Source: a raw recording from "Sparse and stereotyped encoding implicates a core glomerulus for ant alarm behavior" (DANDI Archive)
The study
The authors image odour-evoked calcium in the antennal lobe, the brain's first smell centre, of living clonal raider ants (Ooceraea biroi). They ask how alarm pheromones are represented across its glomeruli, and how alike this is between individuals. The collection includes alarm pheromones, general odorants and a paraffin oil control.

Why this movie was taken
It belongs to the unilateral alarm pheromone set. A worker, 92-99 days into adulthood, received 48% 4-methyl-3-heptanone from 2.3 to 7.3 s. Olfactory sensory neurons express GCaMP6s (ObirOrco-QF2, 15xQUAS-GCaMP6s; the line also carries ie1-DsRed); their axons end in the glomeruli and brighten as calcium rises. Two-photon, right antennal lobe; up is lateral, right is anterior, though the picture may be rotated or mirrored. Left panel: fluorescence, dim planes brightened. Right panel: largest dF/F among planes against the first two volumes, black 0% or less to white +150%; falls are not shown, and movement or depth drift can cause speckle, patches or bright edges. Maximum projection of 8 of 33 planes, 15 µm apart (35-140 µm deep), so depth is lost and intermediate planes are missing. Sideways shifts corrected, bleaching not. 40 frames, about 1.2 s apart, 0-47.18 s; 0.385 µm per pixel.

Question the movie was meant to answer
Does fluorescence in the antennal lobe change around the odour, and if so where, when and for how long?

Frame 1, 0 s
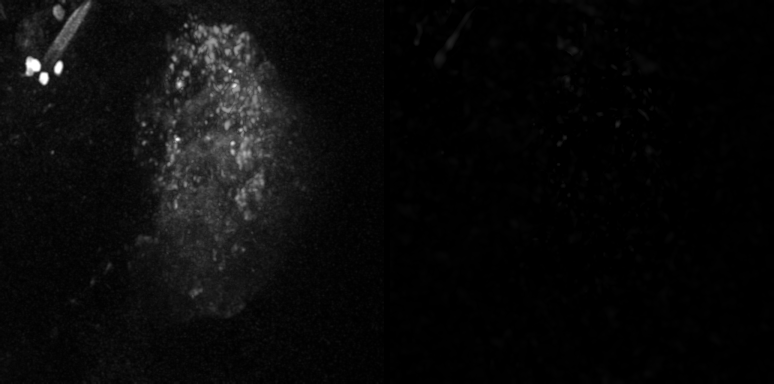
The antennal lobe is waiting at rest, about 2 s before the alarm pheromone arrives. Olfactory sensory neurons in the antenna send axons here, where those expressing the same odorant receptor generally converge on one glomerulus and synapse onto projection neurons and local interneurons. An odour that opens a receptor's Orco-containing channels makes its neurons fire, calcium enters their terminals, and GCaMP6s brightens there, so the signal reports sensory input to the lobe rather than its output. Ants have hundreds of receptors and glomeruli; the test is whether 4-methyl-3-heptanone recruits many of them or just a few.

At this moment the sensory axons and terminals show only resting GCaMP6s fluorescence, which fills an elongated lobe with dense bright puncta toward one end and along its flanks, and a dimmer, more diffuse neuropil toward the other. That unevenness probably reflects indicator level, axon packing and depth rather than ongoing activity. The very bright rounded bodies and the strand outside the lobe lie away from the glomeruli and may be DsRed-marked or autofluorescent tissue. No glomerulus stands out in dF/F, only faint scattered specks, but this volume is part of the baseline, so near-zero change is expected and steady spontaneous firing would be invisible.

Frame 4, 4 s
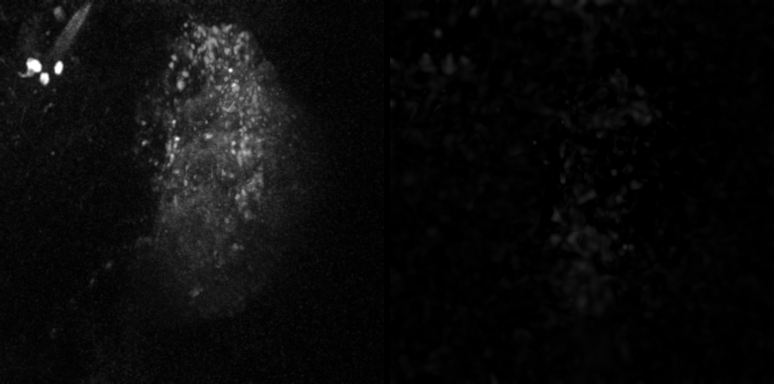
About 1.3 s into the pheromone pulse, the sensory axons show no convincing response in any glomerulus. Faint dF/F patches, far below the +150% ceiling, have gathered in the diffuse-neuropil half of the lobe, with a weaker band nearer the densely punctate end. A modest calcium rise in some terminals could produce them, but they have ragged edges rather than a compact glomerular outline.

Tissue movement is the stronger explanation for much of this. The patches were already emerging at about 2.4 s, when odour had barely started to flow, and the very bright bodies outside the lobe, which lie away from the glomeruli, gained dF/F at the same time. The far border of the diffuse half has also faded, as if the brain had shifted slightly in depth. If responsive terminals exist in the sampled planes, they are either not yet strongly driven or hidden in this background; a glomerulus-shaped rise that fades after odour offset would be more persuasive.

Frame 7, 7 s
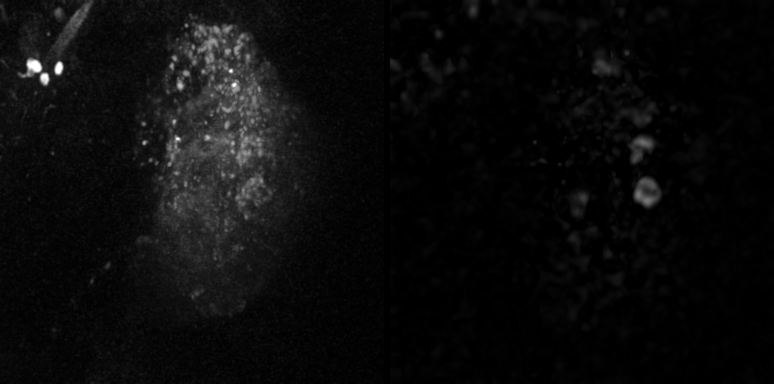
A small set of sensory axon terminals is now responding to the alarm pheromone. Between about 5 and 6 s, calcium rose in a compact, round glomerulus on one flank of the lobe and in a hook-shaped neighbour toward the punctate end. Both strengthened by 7 s, and the round one also brightened in raw fluorescence. Unlike the earlier patches, which dispersed, these rises keep their place and outline, so tissue movement is a poor explanation.

The round glomerulus rises more at its rim than in its core. In other Hymenoptera sensory axons often end mainly in the glomerular cortex, which could explain this. Weaker signals at the punctate end and, by 7 s, on the opposite flank are less certain; a spot at the far tip at 6 s did not last.

The lag of roughly 2.5-3.7 s after odour onset probably combines odour delivery with slow GCaMP6s kinetics. Most of the sampled lobe stays quiet, suggesting sparse recruitment so far.

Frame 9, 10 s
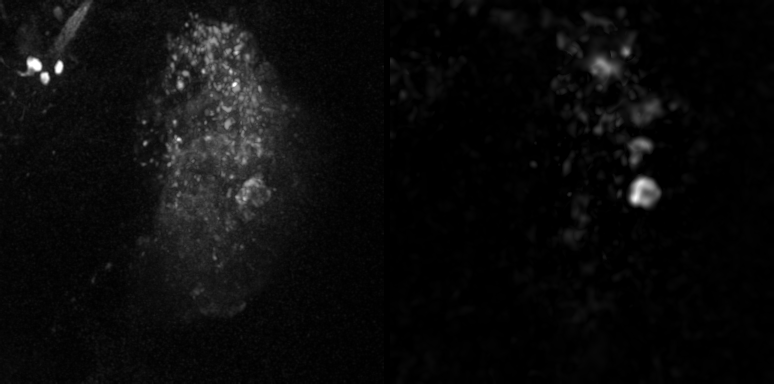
The pheromone has been off for about 2.4 s, yet the sensory terminals in the round glomerulus are still gaining calcium signal. Its dF/F climbed at each volume, strongest along one side of the rim, and its outline now stands out in raw fluorescence too. Slow GCaMP6s decay could hold a signal up but would not readily make it keep rising, so these neurons are probably still firing, perhaps because odour lingers in the airstream or antenna.

The hook-shaped neighbour has levelled off since about 8 s, so the two glomeruli follow different time courses, perhaps reflecting receptors of different sensitivity. A broader area beyond the hook strengthened by 8 s and persists, making it a plausible, weaker third responder. The opposite-flank signal has faded and remains uncertain.

A patch at the punctate end brightened abruptly by 10 s, but with scattered specks around it as one nearby bright punctum dropped from view, so movement may contribute.

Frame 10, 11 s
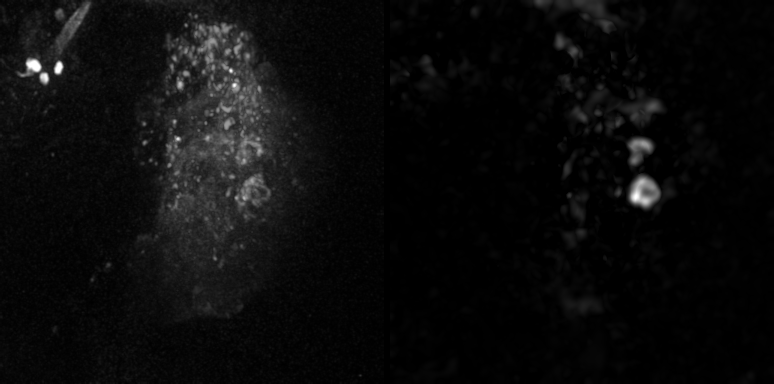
The sensory terminals of the round glomerulus and its hook-shaped neighbour are still holding high calcium about 3.6 s after the pheromone ended. The round one has stopped climbing steeply: its peak is similar to the last volume, still on the same side of the rim, though the ring around its dimmer core looks more even. The hook has begun to rise again after its pause, by roughly a quarter, and its outline now shows in raw fluorescence. Continued firing to lingering odour would explain the hook's gain; it or slow calcium clearance could sustain the round one's plateau.

The abrupt patch at the punctate end has vanished within one volume, while the nearby bright puncta are visible again. GCaMP6s signal that large would normally fade more gradually, so a brief depth shift is the better explanation. The broader area beyond the hook is about as bright and large as before, although its edges now spread into an irregular band. It built up over the same seconds as the two main glomeruli and outdid comparable areas elsewhere in the lobe, so it remains a plausible weaker third responder. The dependable response is two neighbouring glomeruli.

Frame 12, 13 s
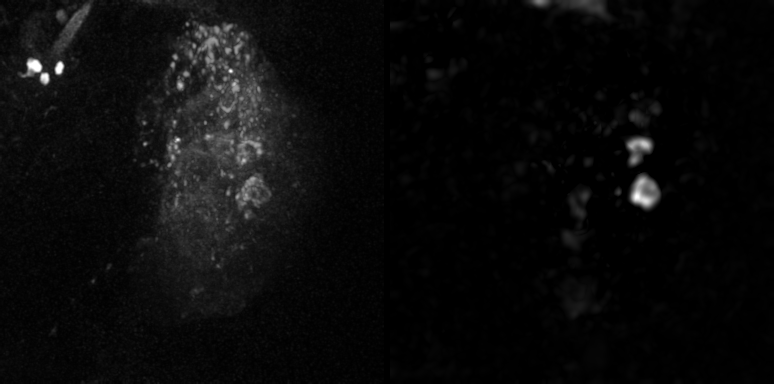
The sensory terminals of the round glomerulus hold a plateau and those of its hook-shaped neighbour are still gaining calcium about 6 s after the pheromone ended, longer than the 5 s pulse itself. The round glomerulus has stayed near its peak since about 10 s, with its rim still brighter than its core. The hook paused near 12 s and by 13 s was the strongest it has been, about a quarter above its level at 11 s. In mouse cortex GCaMP6s fluorescence halves in about 0.4-1.8 s once firing stops (PMC4177405), so lingering odour or prolonged receptor activation probably keeps both sets of neurons firing.

The area beyond the hook shrank at 12 s and is now only a few faint spots. Its rise with the pulse and fall soon after fit a weaker response that ended sooner, although its changing outline allows some movement. In the diffuse half, one faint patch lies where the opposite-flank signal appeared at 7-8 s, so it could be the same weak responder returning. The other new patches came as the puncta at the far end rearranged and tissue beyond the lobe gained dF/F, so a depth shift explains them better than late recruitment.

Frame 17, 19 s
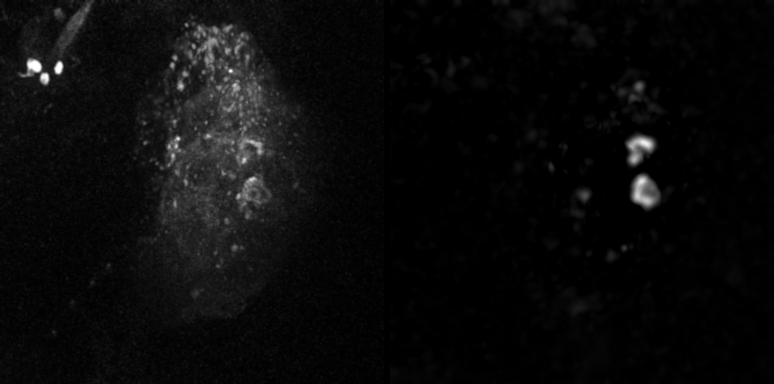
The sensory terminals of the two responding glomeruli remain strongly loaded with calcium about 12 s after the pheromone ended, but they follow different courses. The round glomerulus kept its plateau to about 16 s and is now declining slightly, as the brightest side of its rim fades toward the level of the rest. The hook-shaped one has gone on rising, by about a quarter since 13 s and most in its shorter arm, so the two are now equal. GCaMP6s decay alone is too fast for this, so firing or slow calcium clearance must persist. If residual odour is thinning, the hook's receptor may be the more sensitive, though slow depth drift could also shift their balance.

Most of the faint patches in the diffuse half vanished by 15-16 s, but one kept its place and formed a C-shaped outline, clearest near 17 s. It sits where a patch first appeared on the opposite flank at 7-8 s, and it persisted at 18 s as the gain beyond the lobe faded. That makes it a candidate weak responder, although its level wavers. At 18-19 s a small round spot also appears toward the punctate end, too late to link to the pulse.

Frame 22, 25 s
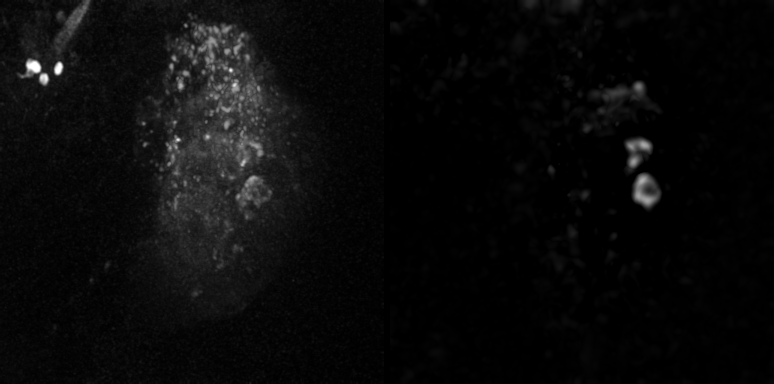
The sensory terminals of both main glomeruli are now losing calcium signal, but in different ways, and about 18 s after the pheromone ended both still stand well above baseline. The round glomerulus lost about a third of its dF/F within one volume, between 19 and 21 s, and has held near that lower level since, with a bright rim around a darker core. Tissue beyond the lobe gained dF/F at the same moment, so a slight tilt or depth shift probably contributed to the step, perhaps on top of waning calcium. The hook-shaped glomerulus fades smoothly instead, from about 21-22 s, by more than a third. That suits firing that wanes as residual odour leaves the antenna or receptors deactivate, with slow calcium extrusion possibly adding to the tail. The two are again nearly equal, so my suggestion that the hook's receptor is more sensitive loses support.

The possible weak responder in the diffuse half kept its place, with its C shape clear at 21 s, then weakened until little remained at 25 s. That fade fits a weak sensory response, though depth drift could also contribute.

Toward the punctate end, the small round spot persists and brightens a little, but the ragged band that spreads beside it at 24-25 s resembles earlier movement patches more than newly recruited terminals.

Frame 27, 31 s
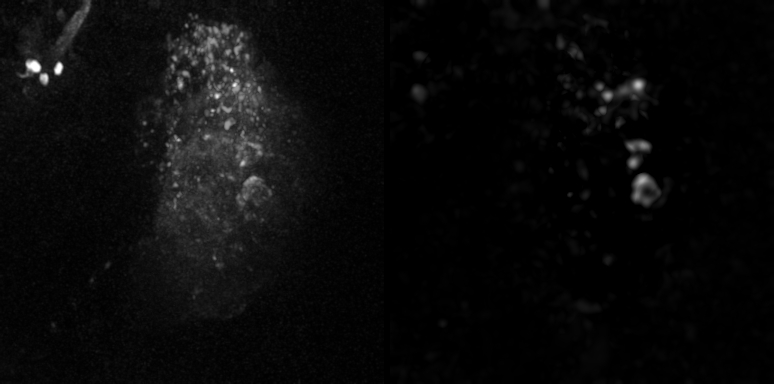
The sensory terminals of both responding glomeruli have lost more of their calcium signal by about 24 s after the pheromone ended. The round glomerulus wavers from volume to volume but ends about a quarter below its level at 25 s; the brightest part of its rim holds up best, while its core darkens further. The hook-shaped neighbour lost about 40% within one volume near 28 s and then levelled off, leaving its two arms as separate patches. Such abrupt steps suggest that tilt or depth shifts are cutting into a slower decline. The remaining tail is probably low-rate firing to residual odour or slow calcium extrusion, although gradual drift could by now add to a lasting offset from baseline.

Toward the punctate end, the small round spot, which has been growing since about 18 s, brightened from 25 to 29 s and now rivals the main responders. A rise that begins some 11 s after the odour ended is hard to tie to the pulse. Similar spots appeared beside it at 30-31 s, one as a raw punctum that nearly doubled in brightness within a volume, while tissue near the bright bodies outside the lobe also gained dF/F. Bright puncta drifting into a sampled plane are therefore the likelier cause, though spontaneous activity in a few terminals remains possible.

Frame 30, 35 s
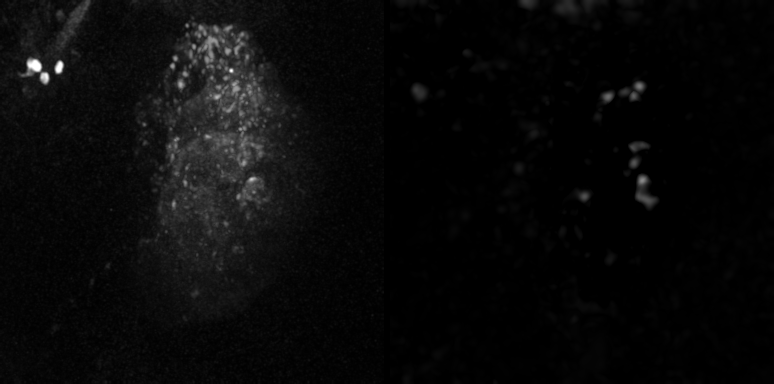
The sensory terminals of both glomeruli are losing signal about 28 s after the pheromone ended. The round one's rim thins on the side facing the lobe's outer flank from 33 s, and by 35 s the ring has opened into an L-shape. Terminals on that side may have emptied first, or a uniform decline may have brought the weakest part to baseline. Slight tilt or depth drift could also do this, and uncorrected bleaching would add to the fall. The hook's two arms stay in place but fade at least as much, to less than half their level at 31 s, so both glomeruli keep only a weak residual signal.

At the punctate end, the ragged surroundings vanished by 33 s, but two compact spots held their positions, nearly steady to 34 s and then dropping at 35 s. Both glomeruli fell at that moment and the whole lobe dimmed slightly, which points to a small depth shift. Local terminal activity remains possible in the spots, although displaced bright puncta still fit. The faint spot in the diffuse half lies where the C-shaped patch was and has flickered there since; it brightened as the rest dimmed at 35 s, so movement now governs its level more than odour does.

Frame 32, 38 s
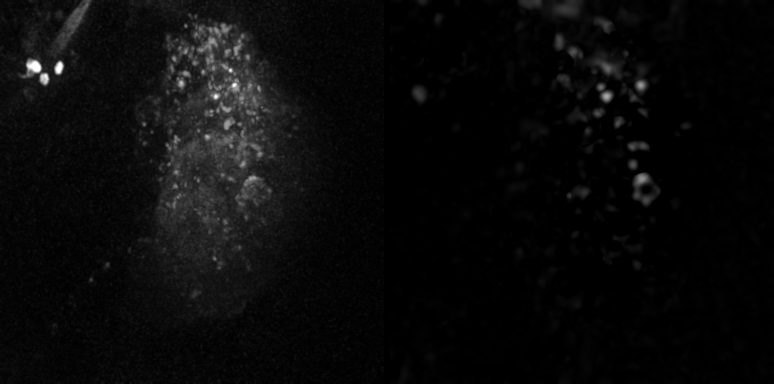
The sensory terminals all around the rim of the round glomerulus still hold some excess calcium about 30 s after the pheromone ended. The ring that had opened into an L by 35 s began to curl back at 36 s and is whole again at 38 s, with its dark core intact. This corrects my suggestion that terminals on that side had emptied first: tilt or depth drift probably hid them. A second burst of firing is less likely, because the hook's two arms stay steady or dim slightly while specks spread across the lobe and puncta at the punctate end rearrange.

The two compact spots at that end brightened abruptly at 36 s, as very bright puncta appeared there in raw fluorescence, and by 38 s many irregular patches surround them. Local spontaneous activity remains possible, but tissue movement explains the whole pattern better. With the brain moving this much, the size of the residual response is now uncertain.

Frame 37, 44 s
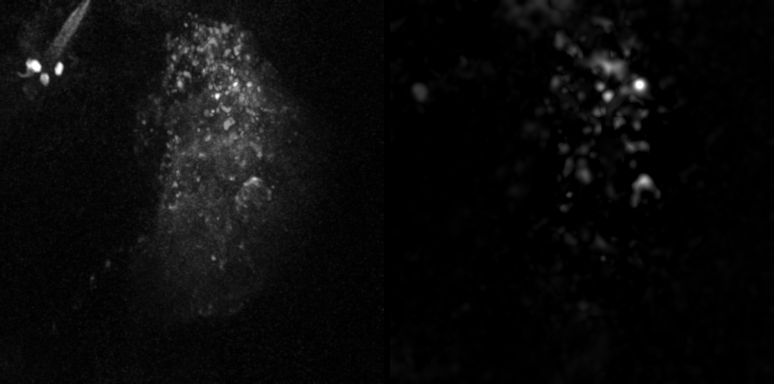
The sensory terminals of the two responding glomeruli carry at most a weak residual signal about 36 s after the pheromone ended. Between 39 and 42 s most scattered patches cleared, giving a steadier view: the hook's outer arm held its level or gained slightly, while its shorter arm faded by 42 s, and the round glomerulus kept only part of its rim, opening from a ring into a C or L. Averaged over the whole glomerulus, the round one's raw fluorescence has returned to about its starting brightness relative to the rest of the lobe. The remnants stay where the response began, which allows a slow tail of firing or calcium clearance, but a lasting depth offset could account for much of them.

At 44 s, patches returned abruptly across the punctate end and into the diffuse half, and one compact spot reached the top of the scale. Several lie where patches appeared at 38 s, and puncta brightened in raw fluorescence too. The brain has probably shifted back to a similar displaced position, perhaps through the ant's own movements. The round glomerulus became an arch at the same moment, so its brighter crest is not good evidence of renewed firing. A burst in the bright spot's terminals cannot be excluded.

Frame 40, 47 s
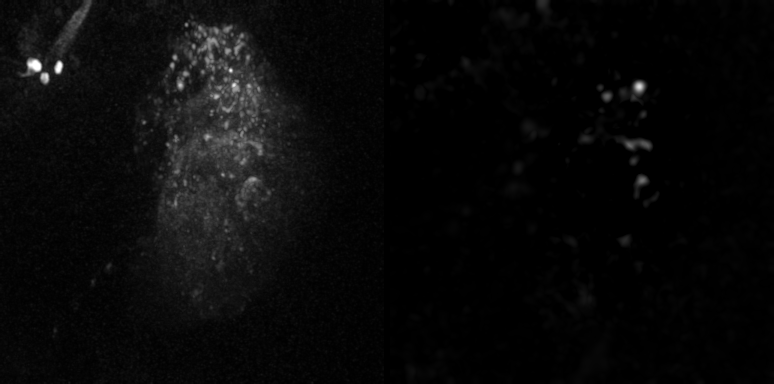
The sensory terminals of the two responding glomeruli end the recording close to baseline, with only a weak remnant of signal about 40 s after the pheromone stopped. The patches across the punctate end and diffuse half lasted through 46 s, then nearly all cleared within one volume. That is too fast and too widespread for GCaMP6s decay, so the brain probably moved back toward its resting depth. One patch on the opposite flank flared at 45 s and went with them, so it is not a late responder.

In this steadier view, the round glomerulus keeps only a dim crest and a rim fragment. The hook's outer arm has stretched into a thin band reaching toward the middle of the lobe, with the shorter arm a faint separate dot. Such changes of outline suggest tilt more than new firing, and neither glomerulus is brighter in raw fluorescence than it began, relative to the rest of the lobe, so true residual calcium is uncertain. The brightest compact spot dims but outlasts the patches, leaving local activity or a lasting displacement possible.

Overall, the movie supports sparse input: two neighbouring glomeruli rose late in the pulse, stayed high for about 10 s after it and declined over tens of seconds, partly in steps that look like movement, with one or two weaker candidates beside them.

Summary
Olfactory sensory neurons carry odour information from the antenna into the antennal lobe, where axons sharing a receptor generally converge on one glomerulus. GCaMP6s in their terminals reports calcium entering as they fire, so the movie shows the lobe's input. No glomerulus stood out at 0 s, and the faint patches at 4 s were probably movement. Between about 5 and 6 s, late in the pulse, calcium rose in a round glomerulus and a hook-shaped neighbour on the same flank. The round one climbed until about 10 s, after the odour ended at 7.3 s, held a plateau to about 16 s, then lost about a third of its signal in one step between 19 and 21 s before declining further. The hook rose more slowly, matched it by 19 s, faded from about 21-22 s and stepped down near 28 s. Only weak remnants were left after 40 s. Lingering odour, prolonged receptor activation or slow calcium clearance could sustain the tail; movement probably shaped the steps. An area beyond the hook, strongest at 8-11 s, is a likely weaker responder. A patch on the opposite flank, seen at 7-8 s and C-shaped from about 16 to 21 s, is a less certain one. Bursts of patches at 10, 38 and 44-46 s were probably brain movement.

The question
Largely answered for where and when. Two neighbouring glomeruli brighten about 2.5-3.7 s after odour onset, clearly at 7 and 10 s, and both remain strong at 19 s. Both rise in raw fluorescence and keep their place, which argues against movement. A repeat trial in the same ant lit the same pair, and weakly the area beyond the hook, which a related alarm compound, 4-methyl-3-hexanol, drove strongly. The opposite-flank patch did not recur. Duration is less certain. The signal is well above baseline at 25 s and weak at 35 s. Relative to the rest of the lobe, raw fluorescence was back to its starting level by about 28-29 s in the hook and 40-42 s in the round glomerulus. Tilt, depth drift and uncorrected bleaching blur both times. Most of the lobe stays quiet, in line with a median of two responding glomeruli out of about 500 in two-month-old ants (PMC11265976). Skipped planes and hidden falls limit any count, and without a paraffin oil trial to compare, the response cannot be assigned to the odorant alone.

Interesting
1. The two glomeruli follow different courses, the round one on its plateau from about 10 s and the hook highest near 19 s. Their receptors may differ in sensitivity or deactivation, or local inhibition may shape their terminals differently. Confidence is low: in the repeat trial both were near their highest by 13-17 s, although the hook then outlasted the round one, and drift could shift the balance. Repeated trials at several concentrations, using all 33 planes, would test it.

2. The round glomerulus brightens more at its rim than in its core, repeatedly from 7 to 25 s, and the repeat trial shows the same ring. Sensory terminals may concentrate in its cortex, as in other Hymenoptera. I am confident of the pattern, less of its cause. Axon and synapse staining, or electron microscopy, could show where the terminals lie.

3. A compact spot at the punctate end grew from about 18 s, was bright by 29 s and outlasted the last movement patches. It could be spontaneous local activity, but confidence is low because neighbouring spots appeared abruptly as raw puncta and its own brightness jumped with movement. Faster imaging with a calcium-insensitive marker in the same axons, plus no-odour and paraffin oil trials, would separate these.

